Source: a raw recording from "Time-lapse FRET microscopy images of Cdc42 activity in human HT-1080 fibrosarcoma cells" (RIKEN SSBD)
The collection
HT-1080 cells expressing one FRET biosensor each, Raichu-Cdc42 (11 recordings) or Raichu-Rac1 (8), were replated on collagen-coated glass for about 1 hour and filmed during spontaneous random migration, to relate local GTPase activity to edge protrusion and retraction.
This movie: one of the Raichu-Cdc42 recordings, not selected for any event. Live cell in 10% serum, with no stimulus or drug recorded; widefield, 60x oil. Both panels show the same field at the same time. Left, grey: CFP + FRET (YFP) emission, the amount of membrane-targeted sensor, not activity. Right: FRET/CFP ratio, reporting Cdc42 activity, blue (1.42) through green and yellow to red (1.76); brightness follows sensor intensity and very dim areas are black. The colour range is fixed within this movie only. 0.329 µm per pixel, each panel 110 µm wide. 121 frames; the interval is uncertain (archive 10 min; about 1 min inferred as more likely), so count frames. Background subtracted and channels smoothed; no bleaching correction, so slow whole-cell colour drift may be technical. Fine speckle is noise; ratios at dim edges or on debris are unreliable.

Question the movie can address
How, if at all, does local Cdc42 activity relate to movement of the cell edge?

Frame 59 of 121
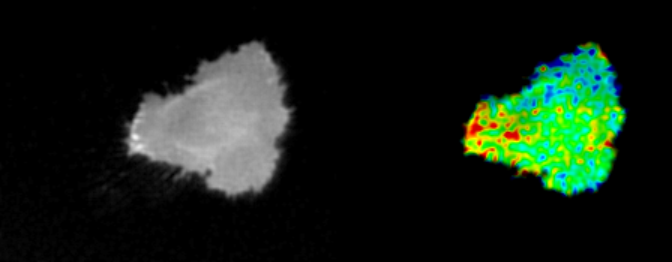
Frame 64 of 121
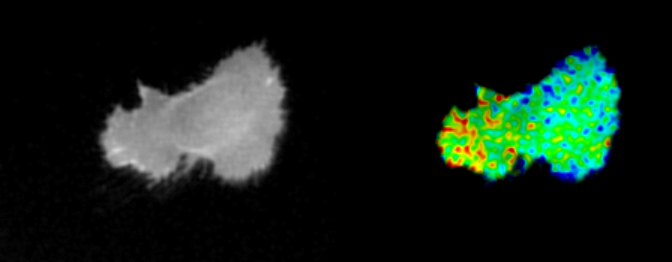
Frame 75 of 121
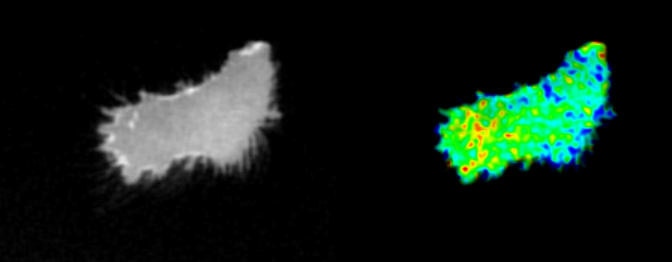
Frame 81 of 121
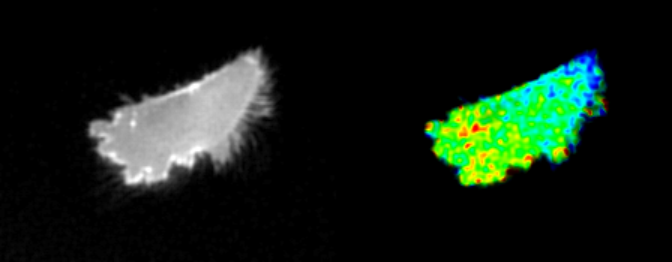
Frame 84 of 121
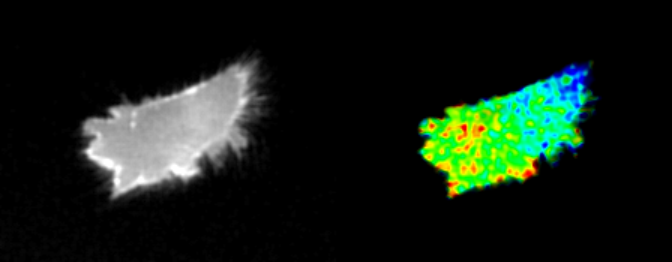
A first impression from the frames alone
The warmest interior Cdc42 zone seems to stay over one patch of substrate while the cell edge moves past it. Seen: the new lobe's hot zone forms near its tip at frames 59-62. The edge then advances about 6 µm, but at frames 66-90 the strongest interior patches remain at about the same place on the substrate, so they lie increasingly behind the rim. A weaker warm patch sits at or near that place at frames 97-117, although the front has moved elsewhere. Warm patches also lay over roughly this location when it was under the cell centre at frames 1-16. Inference: either Cdc42 is activated where the cell is locally anchored (maturing adhesions or matrix), which could help explain why activity trails edge movement, or the two channels have a field-fixed shading difference. The notes treat these patches as a front zone or as isolated hot spots and do not test whether they are fixed in space. Positions were read from contact sheets and are approximate.

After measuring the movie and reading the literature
A stationary "hot spot" on a fixed image pattern
A warm Cdc42 patch stays in one place while the cell moves over it, but it sits in a fine false pattern that is fixed to the camera or optics and recurs in all 4 recordings examined; the broader patch was clear in only 1 of the 4, and its cause is unresolved but probably technical.

The test that could have closed this case did not. The broad warm patch is not reproduced at the same camera position in any of three other recordings (0 of 3), so its cause remains unproven. Stage-shift, blank-image and adhesion tests cannot be run on these files.

What the first reader saw is real, in one cell. From frame 59 to 92 the rim advances 17 µm while the hot-zone centre follows with a slope of 0.27. The spot is warmer than its ring in 78 of 79 measurable frames, including frames 1-30, before the lobe exists. At frame 86 another place is warmer. The cell largely leaves the site at frames 36-57, and on return the local pattern matches the old one at r = 0.96.

Much of this is not signalling. Fine structure correlates at 0.93 between early and late frames in image coordinates and at zero in cell coordinates, a test that recovers an implanted cell-fixed pattern (r = 0.71). The same fine pattern occurs in 4 of 4 recordings at crop offsets that agree with each other (five pairs directly; the sixth at its predicted offset). Different cells on different ground cannot share this through biology, so it belongs to camera or optics. The patch's 5 px core is positive in all four movies, but weaker elsewhere.

The remaining broad part is specific to this recording. It belongs to a residue spread over the whole field and present at every scale (r 0.75-0.82), and it fades under brighter parts of the cell. That favours an uncorrected background or passive substrate signal, which is inference. Against it, the patch's own contrast rises with brightness (r = 0.42). Substrate-anchored Cdc42 activation therefore stays possible, at about one in ten.

What survives correction is the expected biology. With the fine field map subtracted, the new lobe remains broadly warm, and by frames 84-92 warmth lies towards the lower-left rim. In this one movie, edge velocity and rim ratio correlate at 0.46 at lag 0, rising to 0.51 after correction, with equal strength at +2 frames and a tail towards activity following movement. The direction agrees with PMC4669460. The fixed pattern therefore did not produce that relation here; other movies were not tested for it.

PMC8418531 already describes false ratio structure from background and shading, and the correction. What is left is a caution for the four Cdc42 recordings examined: interior spots of a micrometre or so should not be read as activity before the field map is removed.

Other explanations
1. Substrate-anchored Cdc42 activation. For: fixed in space; broad patch in this movie only; patch contrast rises with brightness. Against: part of the detail is the shared pattern; the residue is field-wide; the pattern is unchanged after the cell largely left. Untested: adhesions. About 10-12%.
2. Passive substrate signal (autofluorescent collagen or debris). Fits a recording-specific, fixed, brightness-dependent residue. Bare site never far from the cell, so not testable. It is counted within the technical 80% and cannot be separated from a background error.
3. Front-following Cdc42 zone. A real, separate component: patch +0.057 at frames 61-65 vs +0.018 to +0.034 at 1-30, and the lobe stays warm after map removal. It cannot explain frames 1-30 or 93-120.
4. Cell-centre or nucleus-fixed pattern. Rejected for the fine pattern in 4 of 4 movies (cell-frame r -0.01 to 0.05). In main it is also low at coarse scale (0.04-0.15), where the test is weaker. In cell08 the coarse 8-20 px pattern is better cell-fixed (0.63) than field-fixed (0.49), so coarse maps elsewhere do contain biology. The nucleus was not tracked.
5. Random speckle. Excluded in main: single-frame r 0.44 at lag 110.
6. Codec or resize artefact. Not periodic, and shared at several different crop offsets; unlikely.

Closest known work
Nearest: PMC8418531 (opened, passages): artefacts in biosensor ratio imaging, including a Cdc42 sensor with a spatially biased background; describes dark-current and dye-slide shade correction. Same: background and shading make false ratio structure. Differs: mainly at the cell edge; no pattern shared between recordings. What is left as new is only a diagnosis specific to this dataset.
PMC7322130 (opened, passages): background-subtraction error in CCD ratiometric calcium imaging; not a spatial pattern.
PMC9009774 (opened, passages): FRET ratio processing tool, pollen tubes.
PMC9188588 (abstract only): camera offset and gain maps, sCMOS.
PMC4669460 (opened): likely source; no field-fixed pattern found in the text read.
PMC4215982 (opened, passages): Raichu-Cdc42 at the membrane; no substrate-fixed zone found.
One search for Cdc42 activation stationary at adhesions gave no match; that search is too thin to show absence.

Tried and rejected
- First cross-movie registration returned NaN; fixed in a check.
- Direct main-cell08 registration failed (minimum overlap 2500 px; real overlap 1399); offset inferred, then checked.
- Full-map subtraction cannot separate optics from persistent biology; at frames 65-80 its peaks lie at the upper rim where the map is sparse or strongly negative, and were not interpreted.
- Attempt to explain the broad patch by the other movies' map: failed.
- Grey background at the bare site: no usable frames.
- Processing: ratios were decoded from display colour of files already enlarged and smoothed; about 1% of pixels clipped low, 0.3% high. Averaging frames reveals a fixed pattern but does not create it, as single frames already correlate at long lags. Background subtraction of the source data could itself have left it. Per-frame median normalisation cannot make local spots.
- Sub-pixel misregistration could account for some of the fine residue; not tested.
- Rac1 recordings were not among the movies that could be opened.

